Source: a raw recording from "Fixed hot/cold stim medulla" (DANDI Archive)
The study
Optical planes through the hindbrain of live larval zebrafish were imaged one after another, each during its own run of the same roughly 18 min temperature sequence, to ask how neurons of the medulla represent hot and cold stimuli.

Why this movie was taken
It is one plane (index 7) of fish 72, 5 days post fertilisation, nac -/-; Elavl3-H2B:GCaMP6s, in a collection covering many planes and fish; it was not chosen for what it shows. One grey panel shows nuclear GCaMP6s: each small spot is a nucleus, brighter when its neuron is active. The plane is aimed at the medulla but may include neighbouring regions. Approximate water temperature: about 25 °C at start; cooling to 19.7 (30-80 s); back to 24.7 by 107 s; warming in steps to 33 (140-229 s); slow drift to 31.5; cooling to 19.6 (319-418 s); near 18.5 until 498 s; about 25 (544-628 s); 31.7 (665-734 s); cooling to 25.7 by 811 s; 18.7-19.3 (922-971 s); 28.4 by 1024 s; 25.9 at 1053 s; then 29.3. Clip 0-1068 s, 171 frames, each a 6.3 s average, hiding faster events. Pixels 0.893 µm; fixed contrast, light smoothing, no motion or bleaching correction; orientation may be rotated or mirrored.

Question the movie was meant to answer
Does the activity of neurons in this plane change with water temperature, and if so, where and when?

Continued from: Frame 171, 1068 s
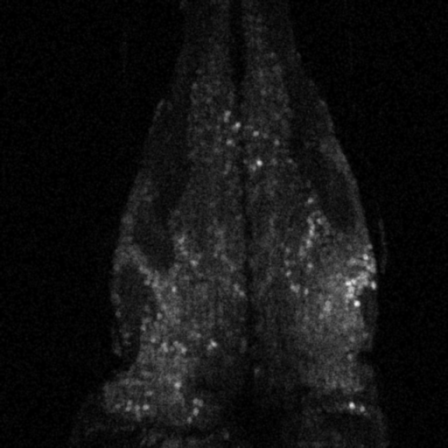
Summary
Temperature-sensing neurons, probably including trigeminal ones, feed hindbrain circuits, whose firing raises nuclear calcium and brightens GCaMP6s. Cold is the strongest drive here. A rostrolateral cluster, possibly outside the medulla proper, was recruited during all three main coolings (25-75, 339-427 and 867-924 s), together with opposite lateral and rostral groups and many medullary nuclei beside the midline. After each ramp the cluster lost about a quarter of its signal and the opposite rostral group nearly half; both then stayed well above warm levels through the holds (to 490 and 974 s), and the caudal medulla barely fell. All dimmed early in rewarming. The cluster's core was modestly active near 25 °C and lower in warmth.

A small, tight group beside the cluster appeared in sustained warmth (220-352 and 697-780 s) and shut off during cooling. Paired lateral chains flared at heat onsets and at most movements, then faded in steady heat. Some nuclei at the cluster's lateral edge brightened with each warming.

The brain jerked during rewarming (101, 528, 993 s), heating (214, 660, 685 s) and once at steady 25 °C (591 s). It also drifted slowly in depth after each temperature change, exchanging visible cells.

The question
Yes at the level of groups, with limits for single cells. Cold recruits the cluster, whose nuclei are few at 0 s, dense in the cold at 892 s, packed in the hold at 484 s and thinned early in rewarming at 521 s, and it recruits much of the medulla. The plane late in the cold holds still largely matches the opening anatomy, so drift cannot easily explain this, and neighbouring planes of the fish and a plane from another fish show the same rise. The warm group repeated twice and stayed bright as the plane returned towards its usual depth, where it is absent at 25 °C. The chains are not a reliable heat signal, because their flares coincide with movement and displacement. Cold level and falling temperature both contribute; movement and arousal are not fully separable, and one unregistered plane without behaviour cannot assign tuning to single cells.

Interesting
1. The lopsided cold response is probably not lateralised processing. In another plane of the same fish both rostrolateral sides respond densely, so tilt of this plane is the likely reason. Confidence is high; volumetric imaging with a reference nuclear label would confirm it.

2. Responses depend on thermal history. Near 21 °C the cluster was strongly active during cooling (402-409 s) but much weaker during rewarming (515-521 and 986 s), and medullary nuclei behaved similarly, as if rising temperature inhibits them. Slow indicator clearance would work against this difference, and the adjacent plane repeats it. Confidence is moderate, because the water readings are approximate and may not equal tissue temperature. Matched temperatures reached from above and below would test it; silencing candidate inhibitory neurons would test the mechanism.

3. Temperature change seems to move the fish. Jerks came in all three rewarmings and near 31-33 °C in both heatings. In neighbouring planes the hot and last-rewarming jerks recur at the same phase while others differ by many seconds, which favours swims or struggles for at least some; the slow drift tracks temperature change and is probably thermal. Tail video or motor-nerve recording, and paralysed or dead controls, would separate behaviour from shift of the mount, and show whether the lateral chains follow heat or movement.

